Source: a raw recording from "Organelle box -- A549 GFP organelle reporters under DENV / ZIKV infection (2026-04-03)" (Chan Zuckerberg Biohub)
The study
Live A549 human lung adenocarcinoma cells, each well carrying one GFP-tagged organelle marker, were imaged in 3D every 6 h on a spinning-disk confocal, as two uninfected wells, one dengue-virus well and one Zika-virus well per marker.

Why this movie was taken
It is one of 9 fields from the dengue well (C3) for PNPLA2, a lipid droplet marker, in a collection recording organelles and cell shape with and without infection. It was not chosen for what it shows. Left: PNPLA2-GFP, a maximum projection that may not span the whole cell depth, gamma 0.7, fixed contrast; the brightest parts can saturate. Right: label-free phase, one plane, reconstructed from brightfield. 0.352 µm per pixel, each panel about 210 µm wide. Four frames, 0, 6, 12 and 18 h after the first; filming began a few hours after virus was added (exact time and dose not given). No channel shows which cells are infected. Cells can move, divide or detach unseen between frames. Bleaching, drift and focus are uncorrected. Fields of one well may overlap and are not independent replicates.

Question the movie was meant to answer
Do the PNPLA2-GFP signal (level, distribution, puncta) and the number and shape of the cells change over 18 h in the dengue well, and does any change differ from uninfected fields?

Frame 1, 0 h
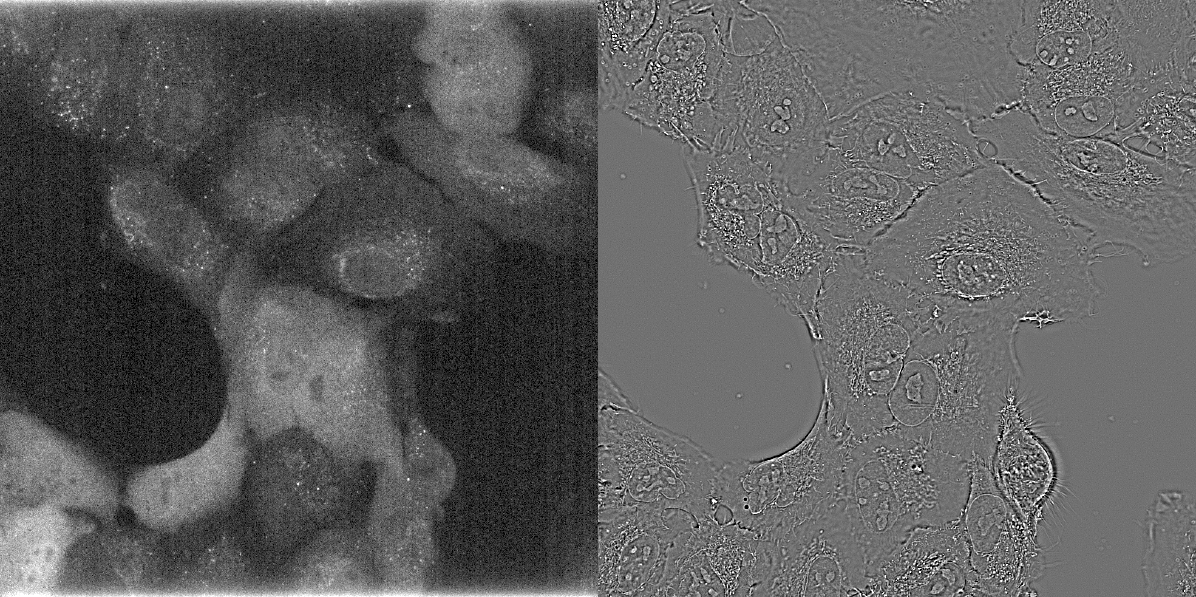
These are A549 cells, a lung epithelial line that stores spare fatty acids as triglyceride in lipid droplets. PNPLA2 (ATGL) is the lipase that starts breaking that store down: it shuttles between cytosol, ER and droplet surface, and its co-activator ABHD5 and inhibitor G0S2 set how fast fatty acids are released for mitochondria and membrane synthesis. In other work, dengue virus replicates on remodelled ER, its capsid protein binds droplets, and infection promotes droplet breakdown by lipophagy. The experiment asks whether the lipase's level or location, or the cells themselves, change as infection could spread.

At this first time point, a few hours after virus was added, the cells look largely healthy: flat and spread, with clear nucleoli and granular cytoplasm, they form a sheet that borders open gaps with smooth, taut edges. One narrow, contracted cell bristles with fine fibres, probably retracting. PNPLA2-GFP differs greatly between neighbours. Dimmer cells carry it as small puncta clustered near the nucleus, probably droplet-associated, and one also shows a perinuclear rim that may be ER. Brighter cells show a diffuse pool that fills even the nucleus but spares nucleoli, suggesting excess soluble protein or a cleaved GFP fragment. Such variation probably reflects expression level; nothing here identifies infected cells.

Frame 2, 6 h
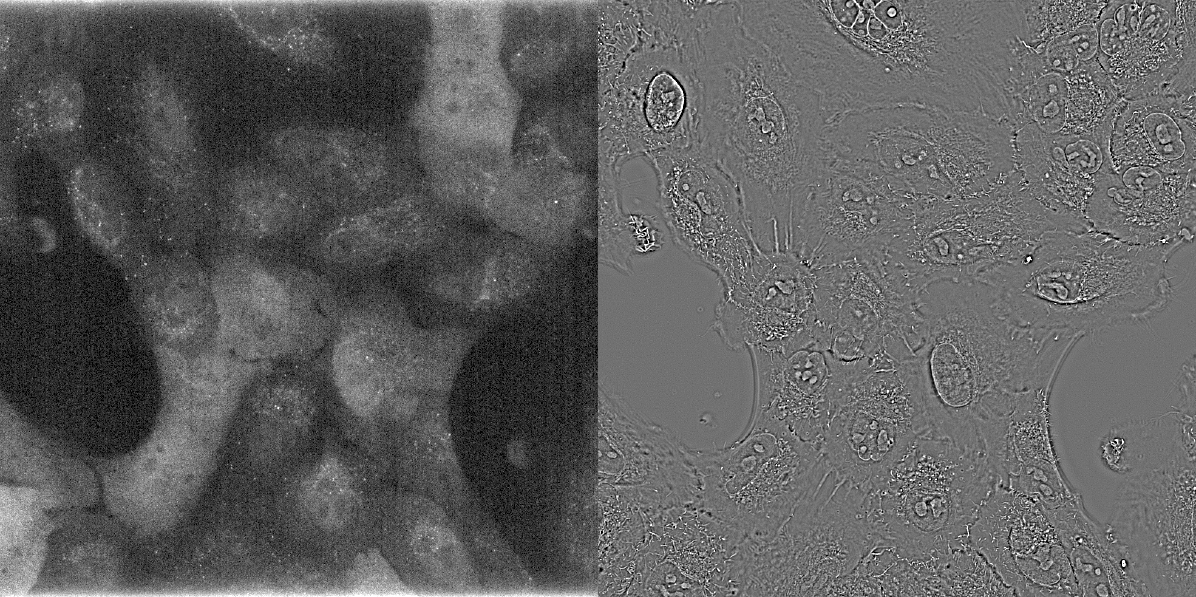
The A549 sheet is remodelling as its cells migrate and spread, and there is no sign of widespread damage. Both gaps have shrunk by more than half, the left from about 5,400 to 2,500 µm² and the right from about 4,400 to 1,900, while the arcs bordering them stay smooth, as expected for edges under actomyosin tension. Uninfected fields close their gaps at a similar pace. The bright central pair appears to have drawn apart, with a dimmer cell now wedged between them. A few more nuclei are in view, from division, immigration or both; no mitosis was caught. Two cells along the top have nuclei that look lobed or multiple. The bristling cell is no longer recognisable, so it may have respread, moved or divided. Two small granular bodies now lie in the gaps, possibly cell fragments or dying cells.

PNPLA2-GFP keeps its two patterns: dim cells hold sparse perinuclear puncta, and brighter cells a diffuse pool, now about 1.4 times stronger in one nucleus than in its thinner, flatter cytoplasm. The cytoplasmic part of the central pool is dimmer, but the typical signal across the sheet has not fallen, so spreading of those cells, or loss of protein from them, fits better than bleaching. Nothing yet points specifically to dengue.

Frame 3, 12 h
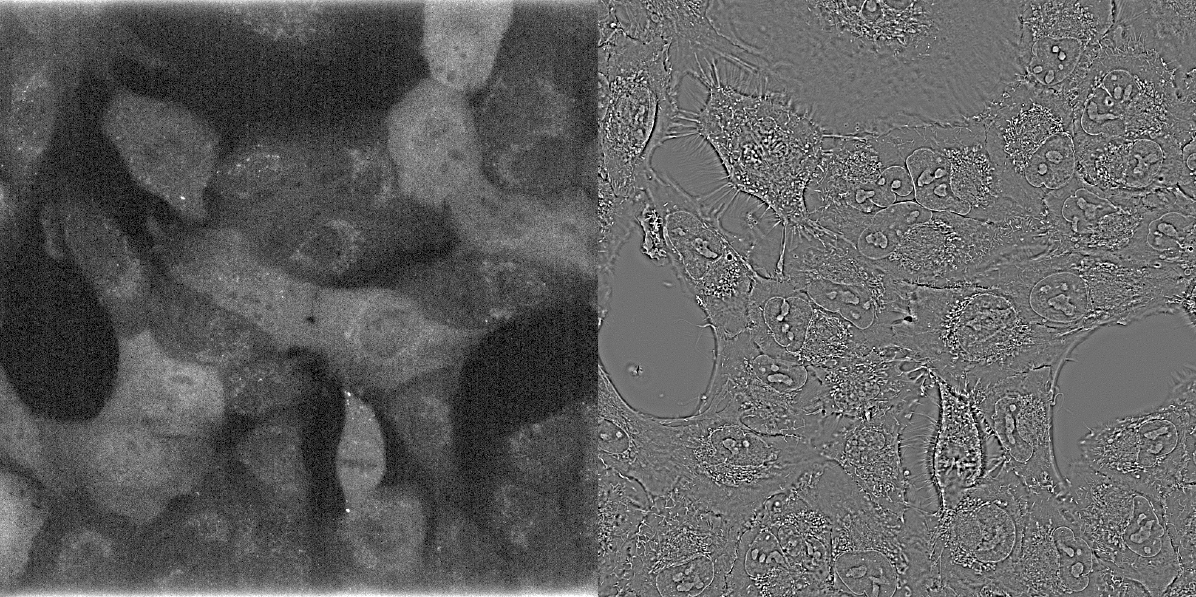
The A549 sheet is still growing and closing its gaps, and this frame catches a division. Low in the sheet, a cell has pulled in to a spindle shape, held by fine retraction fibres. Its PNPLA2-GFP is nearly uniform, with no nuclear outline, except for a dark band about 13 µm long across its middle. This is most likely a metaphase plate: after nuclear envelope breakdown, condensed chromosomes exclude the soluble protein. Bright puncta collect at its tapered ends, perhaps droplets or vesicles left in the retracting tips.

A second cell, toward the upper left, has also contracted, trailing long fibres and opening spaces beside it. It may be entering mitosis or simply retracting, so the bristling cell at 0 h could likewise have been rounding to divide.

Elsewhere, cells have advanced into both original gaps. Dim cells keep sparse perinuclear puncta and bright cells their diffuse pool, and the typical lipase signal is unchanged. Detectable puncta are fewer, however, at about 70 in the field against about 105 at 6 h. That could mean less lipase on droplets, but different cells in view, a thicker, more crowded sheet or a small focus change would also hide such small spots. Continued division argues against widespread damage, but cannot show which cells are infected.

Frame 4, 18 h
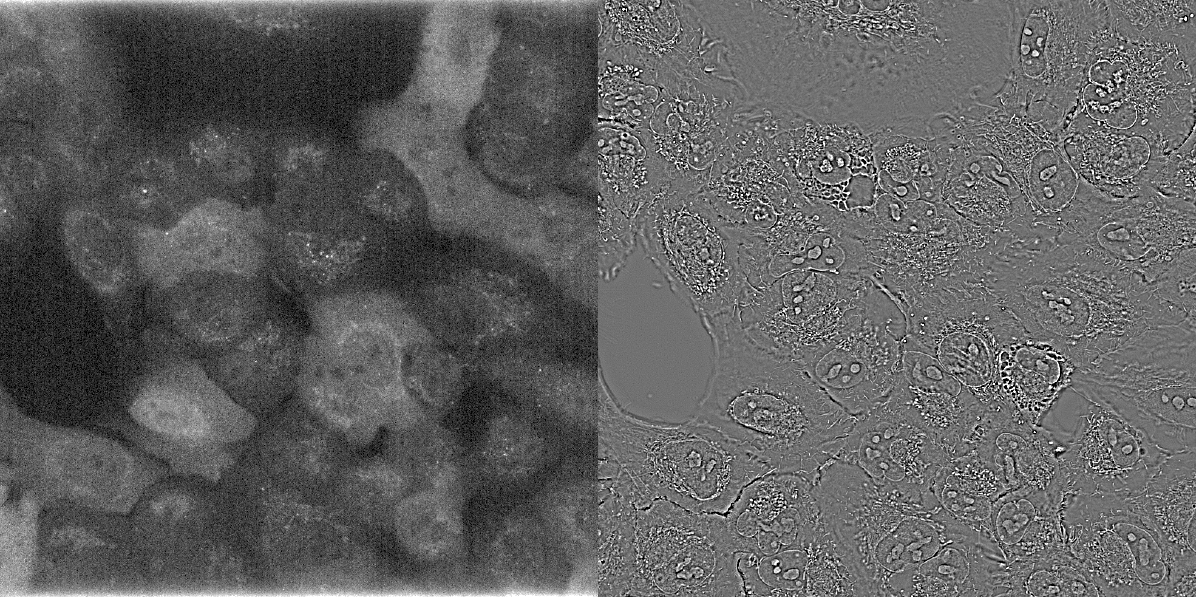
The A549 sheet keeps filling in, but a few cells now look abnormal. The right-hand gap has shrunk to a small wedge, while the left gap has stopped closing, at about 1,400 µm². The smooth area at the top is a very thin, spread cell, with more texture and slightly more signal than the open gaps. The metaphase cell has gone from its site, with flat interphase cells there; it probably finished dividing, but I cannot identify its daughters. The contracted upper-left cell has gone too, replaced by several compact cells, so it may have divided or respread elsewhere.

Two cells, one beneath the thin upper cell and one beside the closing gap, now hold a honeycomb of vacuoles around the nucleus, not evident there at 12 h. The vacuoles look optically less dense than nucleoli and lack PNPLA2-GFP, with no clear lipase rim. They are therefore more probably fluid-filled, such as swollen endosomes or dilated ER, than lipase-coated droplets, which usually look dense. Infection or other stress could cause them. A cell at the upper right is different: its coarse, bright structures lie inside a deeply lobed nucleus and are probably nucleoli.

One dim central cell shows brighter perinuclear puncta, and a bright cell below has strong nuclear signal. The sheet's typical PNPLA2-GFP level is unchanged, and puncta are about as sparse as at 12 h.

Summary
A549 cells store fatty acids as triglyceride in lipid droplets, and PNPLA2 (ATGL) begins their release. It moves between cytosol, ER and droplet surface, so location, co-activators and inhibitors matter as well as level. Dengue might tap this store: in other work, infection sends droplets to autophagy and depletes triglyceride [PMC3185800].

At 0 h, dim cells carried PNPLA2-GFP as perinuclear puncta, and brighter cells carried it as a diffuse pool that also filled the nucleus. Both patterns lasted 18 h. The cells spread into both gaps: by 18 h the left had fallen from about 5,400 to 1,500 µm² and the right was a small wedge. Nuclei rose from the mid-twenties to about forty by eye, through division, immigration or both. One cell was probably in metaphase at 12 h. At 18 h two cells held perinuclear vacuoles.

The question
Level: the typical PNPLA2-GFP signal over the cells stayed within about 4% across the four frames, and was also nearly steady in three uninfected fields. Individual cells differed.

Distribution: detectable puncta fell from about 130 at 0 h to 70 at 12 h and 80 at 18 h. They also fell in two of three uninfected fields (by about 30%; the third was flat) and in two other dengue fields (by about 40 and 55%). The larger falls in dengue fit droplet breakdown but do not show it: these are fields of a single infected well, ranges differ between fields, and crowding, focus and bleaching were not controlled.

Cells: number rose and cells became more crowded and compact, with no widespread rounding or loss. Uninfected fields also filled their gaps. Coarse vacuoles at 18 h are the main change inside cells. Without an infection marker, none of these changes can be assigned to dengue.

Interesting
1. Vacuoles surround the nuclei of two cells at 18 h. They exclude PNPLA2-GFP and look less dense than nucleoli, so swollen endosomes or dilated ER are more likely than droplets. Another dengue field has two strongly vacuolated cells at 18 h, but uninfected fields contain a cell with a cluster of coarse round bodies from 6 h and one with small dark vacuoles at 18 h, so the feature is not clearly dengue-specific. I am confident they are present, but not of their cause. Staining for neutral lipid, LAMP1, ER and dengue NS3 or dsRNA, with more control fields, would separate these.

2. One cell at the top appears exceptionally broad (at least about 80 µm), thin and low in PNPLA2-GFP, with a crowded nuclear region at 6 h that may be multinucleate; another at the upper right has a deeply lobed nucleus. The broad cell could be polyploid or senescent, or reflect cell fusion or failed cytokinesis. I am moderately sure it is one cell; broad, thin cells also occur in an uninfected field. Membrane and DNA stains, plus β-galactosidase, would test this.

3. PNPLA2-GFP sometimes exceeds cytoplasmic levels in the nucleus (about 1.4-fold in one cell at 6 h, and in another at 18 h). Bright uninfected cells also show nuclear signal, so it probably reflects expression of the tagged protein more than infection. Full-length fusion should be too large to diffuse freely through pores, so cleavage, active import or nuclear capture during mitosis is possible; cell thickness and blur may contribute. I am unsure. Anti-GFP blots, single-plane imaging and frequent imaging through division would help.

